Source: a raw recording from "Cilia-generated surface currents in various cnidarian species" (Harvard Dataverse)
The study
Live cnidarians of many groups (corals, anemones, octocorals, hydrozoans, jellyfish and others) were filmed with fluorescent beads to trace any water movement along the body surface. There are usually three specimens or colonies per species, with no recorded treatments or controls.

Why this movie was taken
It is one of three recordings of this whip black coral, an unbranched axis bearing six-tentacled polyps. A concentrated suspension of 63-75 µm beads was applied; when is not recorded. Magnified colour video, red fluorescence lighting, single view. Beads are bright dots, clumps or clouds, and discs when out of focus; no tissue stain is recorded and cilia are not labelled. 300 frames, 0.1668 s apart, 0.0 to 49.9 s of a 143 s video (one frame in 5 kept, dark margins cropped); about 19 µm/pixel (rough). Orientation is unknown; the animal may extend beyond the view, and the round black border is the edge of the optics. Beads can also move by sinking, leftover flow or the animal's own movements, and can stick in mucus; whole-view shifts and focus or brightness changes can come from the camera or operator. The recording may be uneventful.

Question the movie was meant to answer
Do beads move relative to the coral's surface, and if so where, in what direction and how fast?

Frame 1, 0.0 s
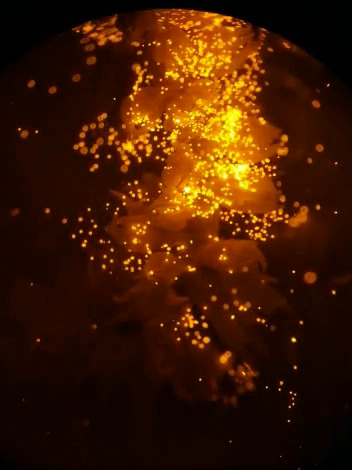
This is a living stretch of whip black coral, a colony of small polyps joined by a thin tissue layer over an unbranched, horny axis. Each polyp surrounds its mouth with six tentacles that cannot withdraw fully in black corals. From other work, black corals catch zooplankton and particles with stinging cells and mucus. In a related whip black coral, beating epidermal cilia drive water at about 0.3 mm/s near the tissue, up toward the mouth and then sideways along the tentacles [PMC13319206]. The beads test whether this species produces such transport; their density is not recorded, and at 63-75 µm they are large enough that sinking could mimic it.

The polyps appear at least partly expanded: broad, tapering lobes, probably tentacles and polyp bodies, overlap along the branch and project into the water, though no mouth can be identified with confidence. The bead load is already heavy and uneven, packed over the tissue and in the recesses between lobes at one end of the colony and sparse toward the other. Loose groups also sit beyond the tissue edges, a blurred, net-like clump clings to the sparse end, and a short file hangs off one flank; they may be held in mucus or simply suspended. One frame cannot separate capture from settling, so ciliary flow remains untested.

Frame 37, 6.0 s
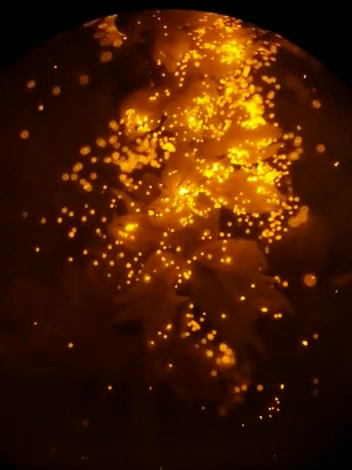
Beads are being carried over and off the polyps, so this stretch of colony shows bead transport relative to its surface. The main lobes and several out-of-focus beads in the surroundings hold position, while two dense patches on the crowded polyps shift toward one flank by roughly 0.4-0.5 mm, about 0.07-0.08 mm/s on the rough scale. Around the points where beads stay brightest, outward paths equal or outnumber inward ones, so gathering toward mouths is not supported; a brief blur and brightening of the whole view near 6 s makes the patches look denser than they are.

The water is still stirred. Off the flank beside the sparse end, bright beads run outward at 0.3-0.5 mm/s, while dimmer ones, probably at another depth, approach the colony at 0.25-0.45 mm/s; most slow within a few seconds, as leftover flow from the bead application would. The loose file beyond the sparse end drifts inward, opposite to the patches, which argues against camera shift or one uniform current.

Ciliary beating, directly or through a sliding mucus sheet, could move the surface patches, but cilia are not resolved and no ingestion is seen. Sinking along sloping tissue or eddies could do the same. The net-like clump at the sparse end slides as one piece, as beads bound in mucus would.

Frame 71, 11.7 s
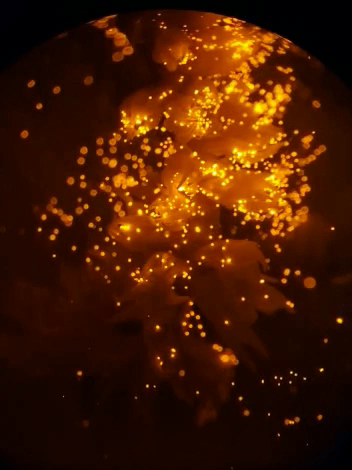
Beads are now leaving the colony on both flanks while compact groups stay on the polyps. The loose raft beside the crowded polyps breaks up and streams outward and toward the sparse end at roughly 0.1-0.15 mm/s, and beads on the opposite flank move away from the axis more slowly, at about 0.03-0.08 mm/s. The lobes and several out-of-focus beads barely shift, so these paths are not camera motion.

Opposite directions on the two flanks argue against a single current. Around three polyps whose folds or openings look like mouths, beads also move outward far more often than inward. That fits the outward limb of the ciliary flow described in other black corals, from the mouth along the tentacles [PMC13319206], but beads sinking off a raised branch, or leftover water diverging around it, would look alike.

The file beyond the sparse end has turned and now spreads outward and toward the crowded end, and single beads cross open water that way at about 0.2 mm/s, so ambient movement contributes. The net-like clump there stretches into a strand and blurs as it swings away, probably mucus-bound beads leaving the focal plane.

The retained groups sit on two or three polyps with fine lines radiating around them, perhaps mouths or mucus strands; no swallowing is seen.

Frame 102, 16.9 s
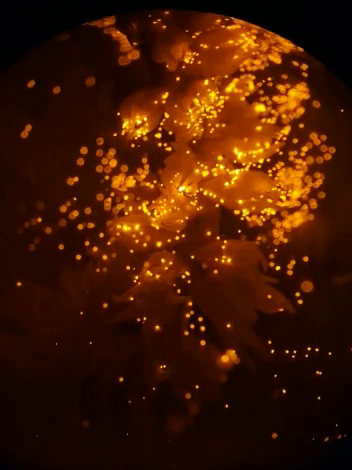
Beads keep sorting into moving and held populations at neighbouring sites on the crowded polyps. One cluster slides steadily along the groove between two broad lobes toward the flank, roughly 0.4 mm or 0.08 mm/s, while a group on the adjoining lobe margin and a bright spot on the next polyp stay put. The lobe faces become barer and beads line their edges. Such local differences fit cilia moving particles along the epidermis, perhaps in mucus, with some beads stuck; gravity and lobe-shaped eddies could still guide them.

The nearby flank raft moves outward and blurs, so its beads are probably leaving the focal plane. On the opposite flank, many beads that had been streaming away have stopped. They are blurred to the same degree as isolated, motionless beads far from the tissue, so they have probably come to rest on a common surface below the colony rather than in its mucus.

Loose beads beyond the sparse end drift toward the crowded end and spread, indicating separate water motion. The strand of blurred beads at the sparse end breaks away from the tissue and drifts off, dimming, in a different direction from the free beads. It held together for more than 10 s, so mucus probably binds it. The groups on radiating lines persist without visible swallowing.

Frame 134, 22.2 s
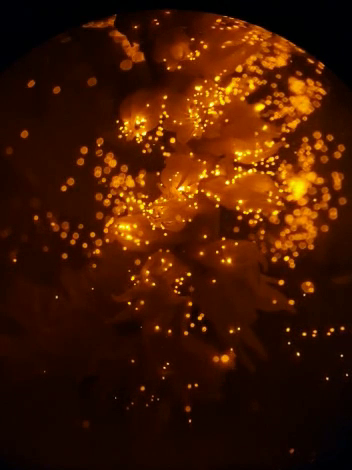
The polyps keep exporting beads toward the flank, where the loose raft is now partly gathering into compact masses. Along the groove between the two broad lobes, beads string out along the lower lobe's margin while both lobes hold still; a few still move at 0.03-0.08 mm/s over or just above the tissue, others hardly at all. Beside the lobe tip, a dense core forms and brightens gradually, creeping outward at only about 0.03 mm/s while discs around it spread. Mucus may bind the core, though beads piling up on a surface below, stacking along the line of sight, or an eddy would look similar.

The file beyond the sparse end, well clear of visible tissue, keeps its order and drifts outward and toward the crowded end at about 0.11-0.14 mm/s, with single beads near it reaching 0.2 mm/s. Beads in open water therefore outpace those on the tissue, so speed alone cannot identify ciliary transport. The defocused beads off the opposite flank stay fixed and equally blurred, again as if resting on a common surface. The groups on radiating lines also persist, with no visible ingestion.

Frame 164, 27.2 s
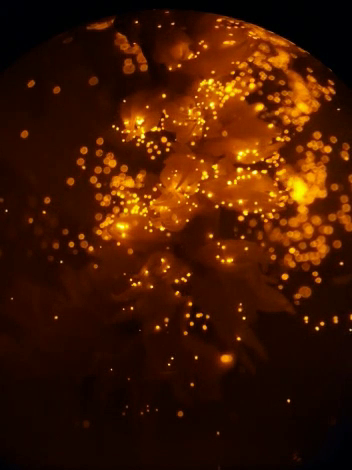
The polyps now show clearer retention alongside continued water transport. Next to the broad lobe's tip the dense core has almost stopped creeping outward, while neighbouring beads join it and enlarge the mass, as mucus accumulating particles would do, or as beads heaping up where they settle. Defocus and overlap along the line of sight could exaggerate the joining. Below it, a looser raft slides past toward the sparse end and outward at about 0.05-0.09 mm/s, so adjacent beads are not all riding one sheet.

Along the lower lobe's margin, many beads now hold position, probably stuck to the epidermis or its mucus, so export along that edge has nearly stopped. On the opposite flank, a polyp's elongated bead group compacts to one bright spot, which fits local gathering, though no mouth or swallowing is visible.

The free file keeps drifting outward and toward the crowded end at about 0.1 mm/s, and other open-water beads there at about 0.2 mm/s. This background movement still exceeds anything seen on the tissue.

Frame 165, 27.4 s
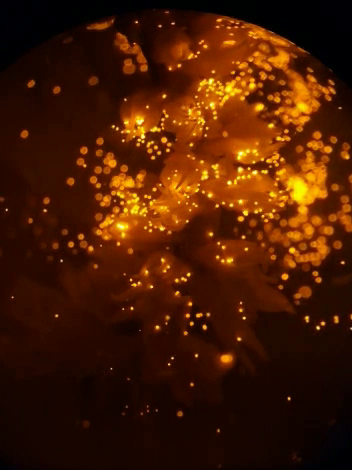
Over this sixth of a second the colony does almost nothing new. The polyps hold their posture, and the dense core beside the broad lobe's tip, the beads on that lobe's lower margin and the groups on radiating lines all stay in place. At the 0.05-0.09 mm/s of the nearby raft, a bead would move only about 10-15 µm, less than the view can resolve, so the stillness neither proves sticking nor rules out slow ciliary transport. Tissue and empty water brighten together, so the lighting or exposure has changed and later gains in brightness need care.

The clearest shifts are in isolated sharp beads, around the sparse end, off both flanks and passing above the polyps. They step about 30-50 µm toward the crowded end while the polyps stay put, roughly 0.2-0.3 mm/s. The shared direction suggests one movement of the surroundings, either bulk water flow or beads sinking or floating within the plane of view, rather than local ciliary driving.

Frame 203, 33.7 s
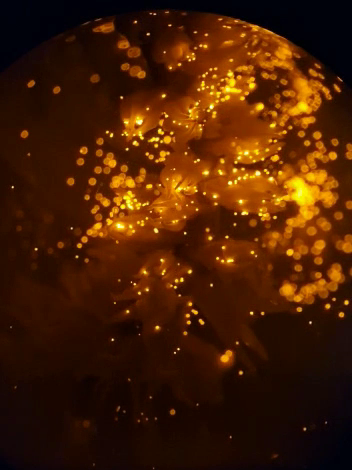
The colony keeps clearing loose beads from its polyps while isolated beads move past faster, and often in another direction. Small sharp beads near the sparse end travel steadily toward the crowded end and outward at about 0.2-0.3 mm/s, crossing open water and passing over the polyps on parallel paths. Bulk flow would explain this, although beads sinking or floating steadily within the plane of view would also move in parallel. The defocused flank raft instead moves toward the sparse end at roughly 0.05-0.09 mm/s, and its leading beads gather into a compact arc. The shared drift alone cannot explain the raft; sinking, a return eddy at another depth, or water and mucus leaving the ciliated polyps all could.

The dense core beside the broad lobe's tip stays put and gains neighbours, perhaps through mucus binding. Along that lobe's lower margin several beads have shifted toward the tip or gone, so those I called stuck were only partly held. The polyp with radiating lines grows barer on its outer lobe but keeps a central group, without visible swallowing.

A pointed lobe beneath the raft dims and loses its distinct tip as the arc arrives, perhaps a tentacle bending or being hidden.

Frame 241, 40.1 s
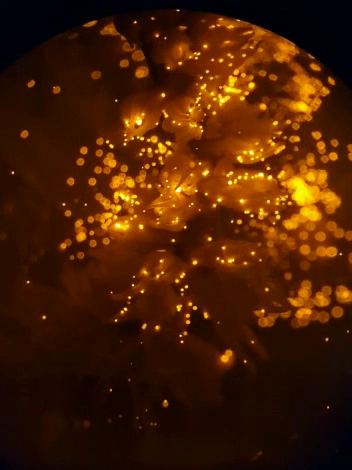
The polyps keep shedding beads from their margins, and the loose raft shows that this outgoing material and the faster drifting beads lie at different depths. Beads gather along the broad lobe's lower margin until about 38 s, then thin out and blur into the recess beside it, while the lobe and much of the bead row on its upper margin hold still. Cilia or sliding mucus could deliver them to the edge, but their growing blur as they leave fits sinking into the gap.

Next to the stationary dense core a second compact mass brightens, perhaps more mucus-bound beads, though overlap in depth could mimic it. The defocused raft advances toward the sparse end at only about 0.04-0.09 mm/s, while a sharp bead passes the opposite way beside it at about 0.23 mm/s. Some raft discs now look clipped along a straight edge and have grown larger, so the raft has probably slipped behind a tentacle and is still moving out of focus.

On the opposite flank, one trailing group spreads outward at about 0.03-0.07 mm/s beside beads that stay fixed. The group on radiating lines remains, with no visible swallowing.

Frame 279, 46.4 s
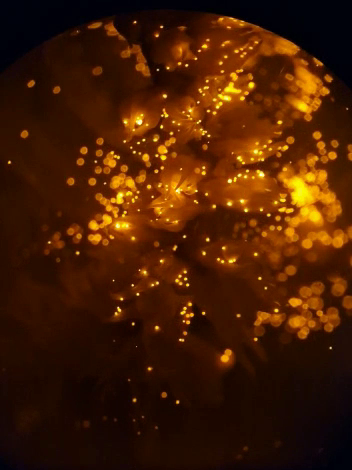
The polyps still shed beads, while the departing raft slows and blurs and the retained masses hold. The raft's discs grow larger but keep about the same spacing as at 40 s, and its leading edge advances only about 0.03-0.05 mm/s. The raft is therefore drifting out of focus, probably sinking, more than it is dispersing; whether mucus holds it together or its beads simply sink side by side cannot be told.

A fresh row of beads appears beneath the broad lobe's lower margin around 43-44 s, then dims and blurs into the recess by 46 s, repeating the earlier sequence. Intermittent delivery by cilia or mucus would fit, but so would beads dropping past the focal plane.

The dense core, its neighbouring mass and most of the upper-margin row remain fixed, probably stuck or at rest. In open water beyond the sparse end, sharp beads travel steadily toward the crowded end at about 0.25 mm/s, the same rate and direction as before. Flow left over from adding the beads should have faded, so this drift is either maintained or due to the beads' own sinking or floating. The group on radiating lines persists, with no visible swallowing.

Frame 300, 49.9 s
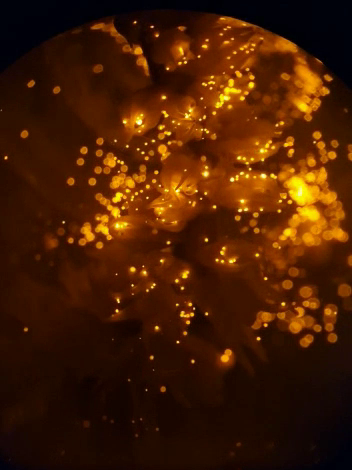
The polyps keep shedding beads in small pulses. Another row appears below the broad lobe's lower margin at about 47 s, then slips into the recess toward the sparse end at about 0.1 mm/s and blurs. The lobe itself stays still. Repeated release fits ciliary or mucus delivery to an edge, but sinking would produce the same blurring if the recess lies lower.

The dense core and most upper-margin beads stay fixed, perhaps in mucus. On the opposite flank, the trailing group creeps outward and toward the sparse end at about 0.04 mm/s past stationary outer beads. Behind the polyps on that flank a dim, broad structure brightens while its surroundings do not, probably a deeper polyp or tentacle expanding or swinging into view, so the colony is not wholly still.

Bead speeds differ sharply: sparse-end beads in open water move toward the crowded end at about 0.25 mm/s, while near neighbours manage only 0.05-0.1 mm/s, and a sharp bead crosses above the slow flank masses at about 0.33 mm/s. Movement probably varies with depth or closeness to tissue. Local bead transport is clear; ciliary driving remains unproven, and no swallowing is visible.

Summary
This whip black coral carries crowded polyps that largely held their posture while a heavy bead load was sorted into shed and retained fractions. The beads visible on the crowded polyps fell by more than half, mostly by 27 s. By 11.7-16.9 s many had moved off the lobes toward both flanks at about 0.03-0.15 mm/s, leaving lobe faces barer and beads along margins and in grooves. At the sparse end a cohesive strand of beads peeled away between 0 and 20 s, probably bound in mucus. From 17 to 27 s a dense mass formed beside the broad lobe's tip and then almost stopped. A looser raft slid past it toward the sparse end, slowing and blurring after 40 s. Beads left the broad lobe's lower margin in small batches at about 38, 43-44 and 47 s. Small groups stayed on several polyps, some among radiating lines, to 49.9 s.

Epidermal cilia are known in black corals and move water past the mouth and along the tentacles at about 0.3 mm/s in a related whip coral [PMC13319206]. They could do this sorting, with or without mucus, but neither was seen directly. Isolated beads drifting at 0.2-0.3 mm/s and sinking probably contributed. No swallowing was visible.

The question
Partly. Beads do move relative to the coral: between 0.0 and 16.9 s they leave the lobe faces while the main lobes and several reference beads stay put. The main paths run along grooves and margins toward one flank, then toward the sparse end, mostly at 0.03-0.1 mm/s. On the opposite flank beads streamed outward at up to about 0.15 mm/s until about 12 s, then most stopped. Around three likely mouths more beads moved outward than inward until about 27 s; after that the two were closer to balance.

The movie does not show that cilia drive this. Early beads near the sparse end ran at up to 0.5 mm/s in leftover flow. From 6 s on, isolated beads drifted one way at a steady 0.2-0.3 mm/s without fading, faster than beads on the tissue. Surface beads could also be rolling or sinking off: the raft blurred as it left, and many beads stopped at one shared depth. Speeds rest on a rough scale and miss motion in depth.

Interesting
1. Several polyps keep small central bead groups, some where fine folds converge, while beads around them move outward (6-27 s). These may be mouths with ciliary flow running away along the tentacles, as described in other black corals [PMC13319206]. Retention and the outward bias are clear; the mouth identity is moderately likely. Close side views with small neutral particles, before and after a ciliary inhibitor, would test it.

2. The broad lobe sheds beads from its lower margin in batches. Mucus could collect beads until a clump detaches, although uneven supply or sinking could also do it. Confidence is low. Mucus staining, neutrally buoyant beads and a changed colony orientation would separate these.

3. Off the flank opposite the raft, many beads stream outward, stop by about 12-20 s and keep the same arrangement to 49.9 s. Most are as blurred as isolated fixed beads far from the tissue, so they probably rest on the chamber or another flat surface; a mucus net or unseen tentacles is less likely. If so, shed beads fall out of reach instead of being caught. Focus stacks and a bare-skeleton control would settle it.

